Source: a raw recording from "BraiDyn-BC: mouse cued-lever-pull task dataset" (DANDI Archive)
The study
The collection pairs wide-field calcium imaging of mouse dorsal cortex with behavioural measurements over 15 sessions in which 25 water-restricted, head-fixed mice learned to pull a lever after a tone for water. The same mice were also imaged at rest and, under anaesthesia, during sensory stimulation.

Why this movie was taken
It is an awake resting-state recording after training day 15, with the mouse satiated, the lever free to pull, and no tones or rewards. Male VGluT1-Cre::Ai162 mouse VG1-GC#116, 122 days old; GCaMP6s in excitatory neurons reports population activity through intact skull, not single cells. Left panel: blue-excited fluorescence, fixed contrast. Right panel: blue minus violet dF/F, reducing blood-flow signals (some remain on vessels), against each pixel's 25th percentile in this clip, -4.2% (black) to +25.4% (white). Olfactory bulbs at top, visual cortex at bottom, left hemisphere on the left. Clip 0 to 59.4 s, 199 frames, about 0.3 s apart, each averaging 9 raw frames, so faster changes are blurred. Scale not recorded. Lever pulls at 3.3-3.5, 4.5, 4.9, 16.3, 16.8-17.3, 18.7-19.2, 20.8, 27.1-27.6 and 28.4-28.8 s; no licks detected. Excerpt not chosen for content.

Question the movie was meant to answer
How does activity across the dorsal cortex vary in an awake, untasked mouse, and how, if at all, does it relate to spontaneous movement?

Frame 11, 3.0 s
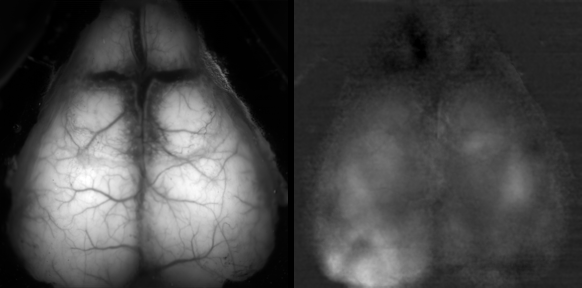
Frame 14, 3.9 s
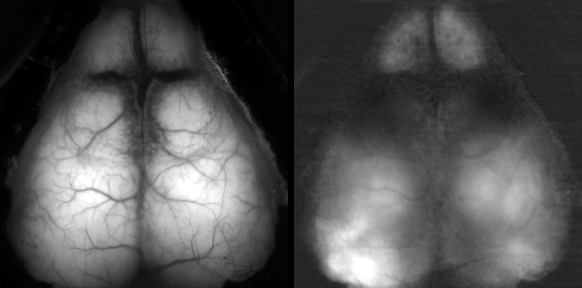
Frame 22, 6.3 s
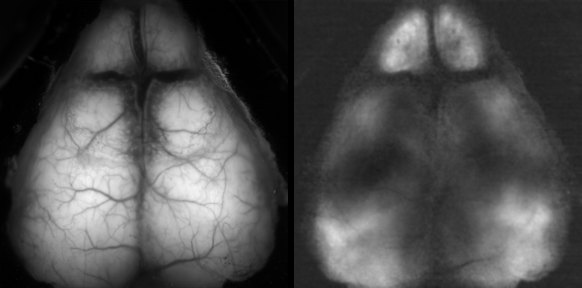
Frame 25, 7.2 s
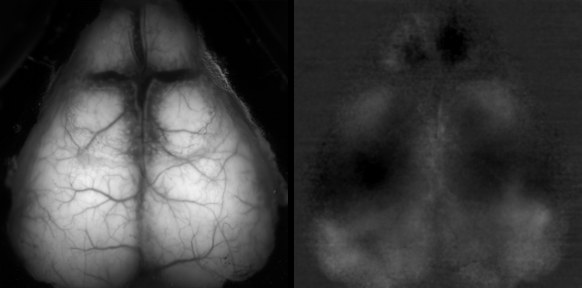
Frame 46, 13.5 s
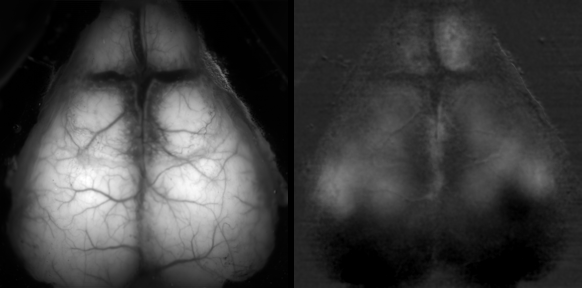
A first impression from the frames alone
The two visual cortices repeatedly act independently while other paired areas stay mirrored. Seen: left visual cortex is strongly active nearly alone at 3.0, 32.1, 45.6 and 48.0 s. At 15.0 s it is below reference while the right is not, and the right is more active at 50.7 s. At 54.3 s the right alone is far below reference. From the notes: left-right correlation is 0.68, against at least 0.93 for frontal and somatosensory pairs. Inference: eye-specific light, eye movement or blinking is plausible. If it persists in darkness, it would mean visual cortex has locally generated dynamics that escape callosal and arousal coupling.

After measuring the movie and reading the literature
One visual cortex sometimes lights up almost alone
In awake mice recorded in darkness, the left and right visual cortex mostly rise together, but about one in five fast rises is one-sided at first and about one in twelve stays one-sided; the looser mirroring of visual cortex is already published, and the cause of the single-sided bursts was not testable here.

The cause was not testable: these files hold no eye position, eyelid or eye-light signal. What follows is what was seen.

In this resting clip the left visual cortex sometimes rose strongly while the right stayed near baseline, for example 23.2% against 0.4% at 32.1 s and 18.4% against 1.0% at 45.6 s. The change is in blue fluorescence itself and survives moving the region by up to 10 pixels. Yet the two sides are not independent: their correlation of 0.68 peaks at zero lag and far exceeds a shifted control of 0.19. Barrel cortex, at 0.86, is also below the reader's stated 0.93.

Across six clips from four mice, V1 was less mirrored than limb somatosensory cortex in 6 of 6. It was reliably below barrel cortex in only one, mouse 48. A detector of fast rises found 17 of 86 V1 events one-sided, against 0 of 141 in limb, barrel and motor cortex. Requiring the other side to stay low for 1.5 s either way leaves 7 of 86, in 3 of 6 clips and 2 of 4 mice, and still 0 of 141 controls. Both hemispheres contributed. This narrows my first version, which counted one-sided events in every clip: in three of the other five, the opposite side also rose within 1.5 s. It also removes my suggestion that bursts favour quiet periods: 12 of 17 were in low-movement bins where 10.7 are expected.

The area-level result is known. Shimaoka and colleagues, the nearest paper opened, reported that monocular V1 is an exception to bilateral ongoing activity in awake mice, on trials without detected eye movements. I did not map the monocular border, so the match is likely, not shown. The source paper's passages read do not report it. What remains is the burst count in a dark box.

Saccades are a reasonable cause (about 40%): V1 has direction-selective saccade responses without retinal input, and left visual cortex prefers temporal saccades. Against this, fast V1 rises (4 to 28 per clip) outnumber the reported 3.1 saccades per minute, some asymmetric episodes last 2 s or more, and the published symmetry deficit does not need eye movements. Weakly coupled local activity (about 35%) and stray light to one eye (about 15%) remain open.

Frame averaging blurs lags and the display floor clips low values, but neither would produce V1-only one-sidedness. Each clip is a single 59 s excerpt, so frequencies may not hold for whole sessions. The reader's inference of dynamics escaping callosal and arousal coupling is neither supported nor excluded; the dataset's right-eye video could decide.

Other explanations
1. Local or weakly callosally coupled V1 activity, about 35%. For: darkness and eye shielding; Shimaoka's low V1m symmetry without eye movements. Against: nothing here separates it from eye-linked input. In 116's two task clips V1 keeps r = 0.79 and 0.67 after the whole-cortex mean is removed, above barrel (0.61, 0.56).
2. Excitation or rig light reaching one eye, about 15%. For: left V1 more variable in 3 of 6 clips (L/R sd 1.55, 1.30, 1.21; in the third, other areas are also 1.11-1.14); the cameras are on the right, though infrared. Against: light shield and carbon cement; L/R about 1 in the other three clips; right-sided bursts occur.
3. Haemodynamic, noise, motion or ROI artefact, under 5%. Against: blue-only signal, ROI jitter and control areas. The violet trace was derived by subtraction, not seen directly.
4. Body movement, about 5%. My earlier claim that bursts favour quiet periods does not hold: 12 of 17 fall in low-load bins against 10.7 expected by chance. So movement is neither required nor excluded event by event.

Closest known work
Nearest: PMC6510533 (opened; Shimaoka et al. 2019). Awake mouse wide-field voltage and calcium imaging: ongoing activity largely bilateral, monocular V1 less so, in task and passive conditions. Same: the area-level result. Differs: pre-stimulus windows of a lit visual task without detected eye movements; one-sided bursts are not counted in the passages read. Left as new: only the burst count (17 of 86, strict 7 of 86, against 0 of 141 in control areas) in a dark box.
PMC9534749 (opened; Miura and Scanziani 2022): direction-selective V1 saccade responses persist after retinal block. Differs: electrophysiology, no bilateral mesoscale imaging.
PMC10506534 (opened): left visual cortex two-photon; saccade-enhanced neurons prefer temporal saccades. Differs: cells, one hemisphere, lit screen.
PMC8253780 (abstract only): whisking decorrelates the two barrel cortices.
Mohajerani et al. 2010: seen only as cited in PMC6510533; not found or opened.

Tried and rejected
ROI misplacement: rejected (jitter). Hemisphere lag: correlation peaks at zero, but several loosely one-sided events are lags or have a response on the other side within 1.5 s (10 of 17; the window can also catch a separate neighbouring event, as at 11.1 s). Quiet-state enrichment: not supported (12 of 17 vs 10.7 expected). Moving vs quiet V1 r: 0.74/0.56, 0.67/0.45, 0.85/0.84, 0.79/0.82, 0.77/0.85, no consistent direction; limb r also falls in the quiet main clip, 0.97 to 0.69. V1 as always least mirrored: rejected; barrel equals or is below V1 in mouse 54 and both mouse 116 task clips, and after removing the whole-cortex mean V1 is below barrel in only 3 of 6. Fixed left bias: absent in mouse 48 and in mouse 116 task clips.
Processing: the 0.3 s averaging blurs short lags and the 25th-percentile baseline and display floor affect 'below reference' statements (left V1 sits at its floor in 6% of main frames), but none would create one-sided rises in V1 only. Each clip is one 59 s excerpt, so rates and r values may not represent the session.

